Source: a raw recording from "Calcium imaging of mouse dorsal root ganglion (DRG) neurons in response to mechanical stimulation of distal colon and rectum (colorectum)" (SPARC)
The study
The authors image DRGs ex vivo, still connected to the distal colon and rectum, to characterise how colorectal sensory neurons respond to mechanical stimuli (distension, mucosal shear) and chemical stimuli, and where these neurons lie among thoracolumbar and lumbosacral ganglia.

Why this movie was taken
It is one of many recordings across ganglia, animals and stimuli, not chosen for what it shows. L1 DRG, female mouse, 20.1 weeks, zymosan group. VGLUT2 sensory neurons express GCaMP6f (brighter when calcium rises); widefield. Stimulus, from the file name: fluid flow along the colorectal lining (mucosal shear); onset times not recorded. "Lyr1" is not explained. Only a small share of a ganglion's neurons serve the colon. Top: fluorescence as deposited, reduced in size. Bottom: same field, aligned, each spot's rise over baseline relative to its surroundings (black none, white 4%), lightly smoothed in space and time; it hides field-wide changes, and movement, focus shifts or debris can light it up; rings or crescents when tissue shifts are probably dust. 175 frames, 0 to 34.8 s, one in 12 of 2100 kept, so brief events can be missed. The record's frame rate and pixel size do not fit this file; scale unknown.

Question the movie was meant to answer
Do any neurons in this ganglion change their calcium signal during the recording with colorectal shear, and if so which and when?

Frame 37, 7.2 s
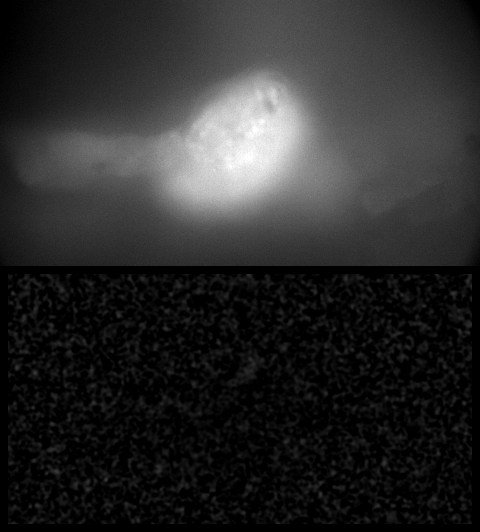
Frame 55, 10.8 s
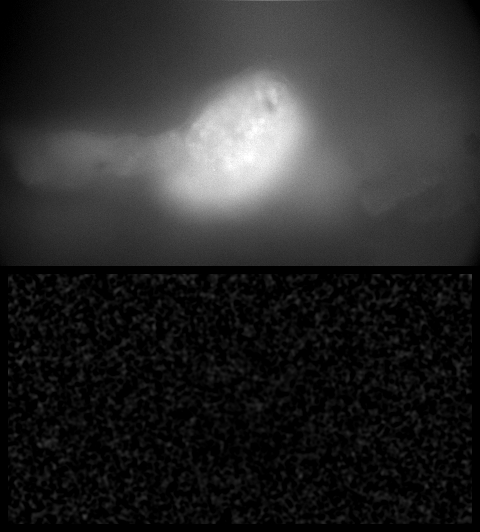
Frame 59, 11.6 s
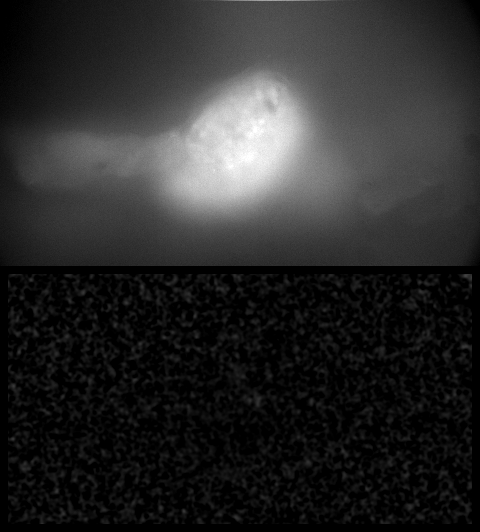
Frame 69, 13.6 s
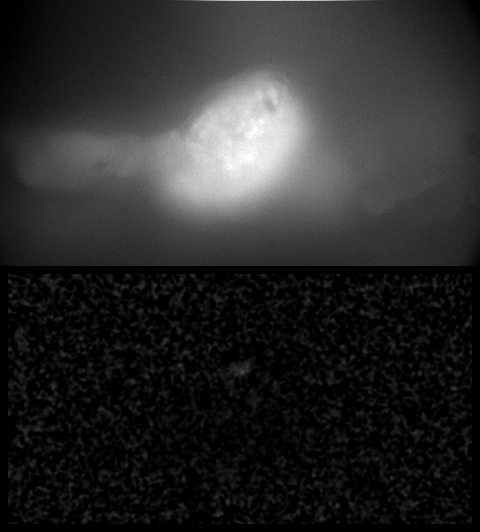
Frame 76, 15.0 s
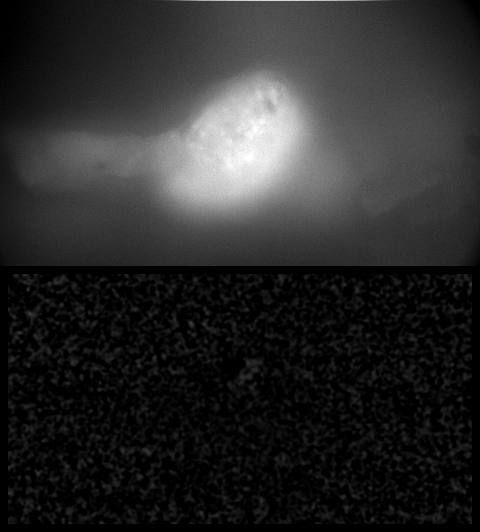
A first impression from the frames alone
A single sensory neuron gives about five brief calcium transients, all while the ganglion trembles. Seen: a round spot brightens by about 1 to 2% near 6.8, 10.4, 12.0, 15.4 to 16.0 and 19.0 to 19.6 s, each time fading in place within about a second, and is absent before and after. At 15.8 s it is bright while the pit-edge streak is almost absent, so the movement signal does not produce it. Known: GCaMP6f gives fast-rising, sub-second to second transients after small spike groups. Inference: a neuron firing a few spikes at a time. If the tremor marks flow, it is a candidate mucosal or low-threshold colorectal afferent in L1, where such cells are scarce; spontaneous firing remains possible.

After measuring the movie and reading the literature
One sensory neuron flickers, perhaps with bowel flow
One cell-sized spot in a mouse sensory ganglion brightened briefly five times while fluid was probably flowing through the attached bowel, which fits a nerve cell firing a few impulses, but one recording cannot show that the flow caused it.

Three tests that the causal claim needs cannot be run here: the full-rate waveform, a no-flow recording with logged valves, and colon labelling. The one repeat available, a second shear movie at another focal layer, did not show the train (0 of 1).

The spot itself is real. At one place about 8 pixels across in the L1 ganglion, fluorescence rises 1.3 to 2.1% near 6.8, 10.4, 12.0, 15.8 and 19.4 s, each time fading within about a second. Five separate events pass a threshold that no other of 282 ganglion sites passes three times.

Display processing did not make it: I measured the fluorescence panel, not the smoothed one. That panel is still reduced in size and keeps one frame in 12, so event number, shape and true size are uncertain. Movement did not make it either: shifts of at most 0.35 pixel predict under 0.1% here, and the events stand out against frames at the same position. Against this, the trace correlates weakly with sideways shift (-0.30) and focus (-0.21), and a dust ring crosses the site in the distension movies. A filled disc in a nearly still field is not what that ring would give. I take it as one neuron firing a few spikes, about 90% likely; transients of about a second suit the source paper's 1.3 s for a single spike, though these are dimmer than its 3 to 3.5% criteria.

Whether shear drove it is open. Tremor from about 5.4 to 27 s probably marks flow, since a similar window appears in 4 of 4 shear movies and neither distension movie. All five events lie inside it. A circular shift gives p = 0.017, but five independent events would do so by chance one time in ten, and the cell was chosen afterwards. It is silent for the last seven seconds of tremor. In the same-layer distension movie the place flashes once, at 24.6 s, between pressure steps, as strongly as 0.7% of sites. That leans towards ongoing firing, as imaged in inflamed mice. A possible pre-stimulus event in the other distension movie did not survive a scan.

The nearest paper, PMC7991386, already reports shear-evoked firing below 2 Hz at single-spike resolution and includes T12-L2 ganglia. A review calls mucosal afferents rare in splanchnic recordings, 1 to 4%. What remains is one unclassified cell: an ordinary result for this preparation.

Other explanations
1. Ongoing firing, or a neuron of another target, perhaps linked to zymosan: about 58% overall. For: the 24.6 s event between pressure steps. Against: 5 of 5 events within the probable flow window. No no-flow record or colon label exists here.
2. Tremor or its beat with the frame sampling: about 3%. For: tremor present, aliased to about 1.9 Hz; dx correlation -0.30. Against: predicted effect under 0.1%, spot spectrum 0.24-0.33 Hz, no bright-dark pair, z 4.7-7.4 against position-matched frames.
3. Dust on the optics: about 3%. For: a ring passes close to this site in both distension movies when tissue shifts 1-2 px. Against: a filled disc in a field moving at most 0.35 px. It remains possible for the single 24.6 s distension event, since three sites in that movie have three or more events.
4. Drifting particle: about 2%. Against: five returns within about 1.5 px.
5. Focus change: about 1%. For: focus index drifts slowly down. Against: correlation -0.21.
6. Satellite glia: under 2%. Against: VGLUT2-driven reporter, disc shape, about 1 s events.

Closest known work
Nearest: PMC7991386 (opened, passages). Same: ex vivo colorectum-DRG preparation, shear, discrete low-rate transients in single neurons, thoracolumbar ganglia included (38.8% of 456 colorectal neurons). Differs: 50 frames/s, 3% criterion, male mice, cells classified with distension. Left as new: only this one unclassified L1 cell in a zymosan-group female.
PMC6513768 (opened, passages): 791 L5-S1 afferents, L6 with 29% mucosal and 18.4% muscular-mucosal. Differs: lumbosacral only.
PMC6288476 (opened, passages): review; mucosal afferents usually silent at rest and rare in splanchnic recordings (4% of mechanosensitive, 1% of all).
PMC11017743 (opened, passages): spontaneous transients in L4 DRG in an inflammatory pain model. Differs: GCaMP6s, in vivo, somatic.

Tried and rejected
Movement, focus and streak as the source. A second cell with a train: none of 282 other sites has three events. Single blips at (299,143), (267,158), (252,121) and (301,170) were not pursued. The 0.2-0.4 s event in Lyr2 distension looked real against position-matched frames (z 4.0-4.4) but 17.1% of sites do as well over the movie, so it is dropped. By 3-frame means the site is only at the 91.5-98th percentile of ganglion windows in the other L1 movies. Lyr1 and Lyr2 as simultaneous cameras: shear pair has no clear lag (r about 0.40 at several), distension pair r 0.88 at 3.2 s, which repeated steps could also give; undecided. L6 and S1 shear: bright sites change both inside and outside the flow window. Search for pulsatile entrainment: nothing closer.

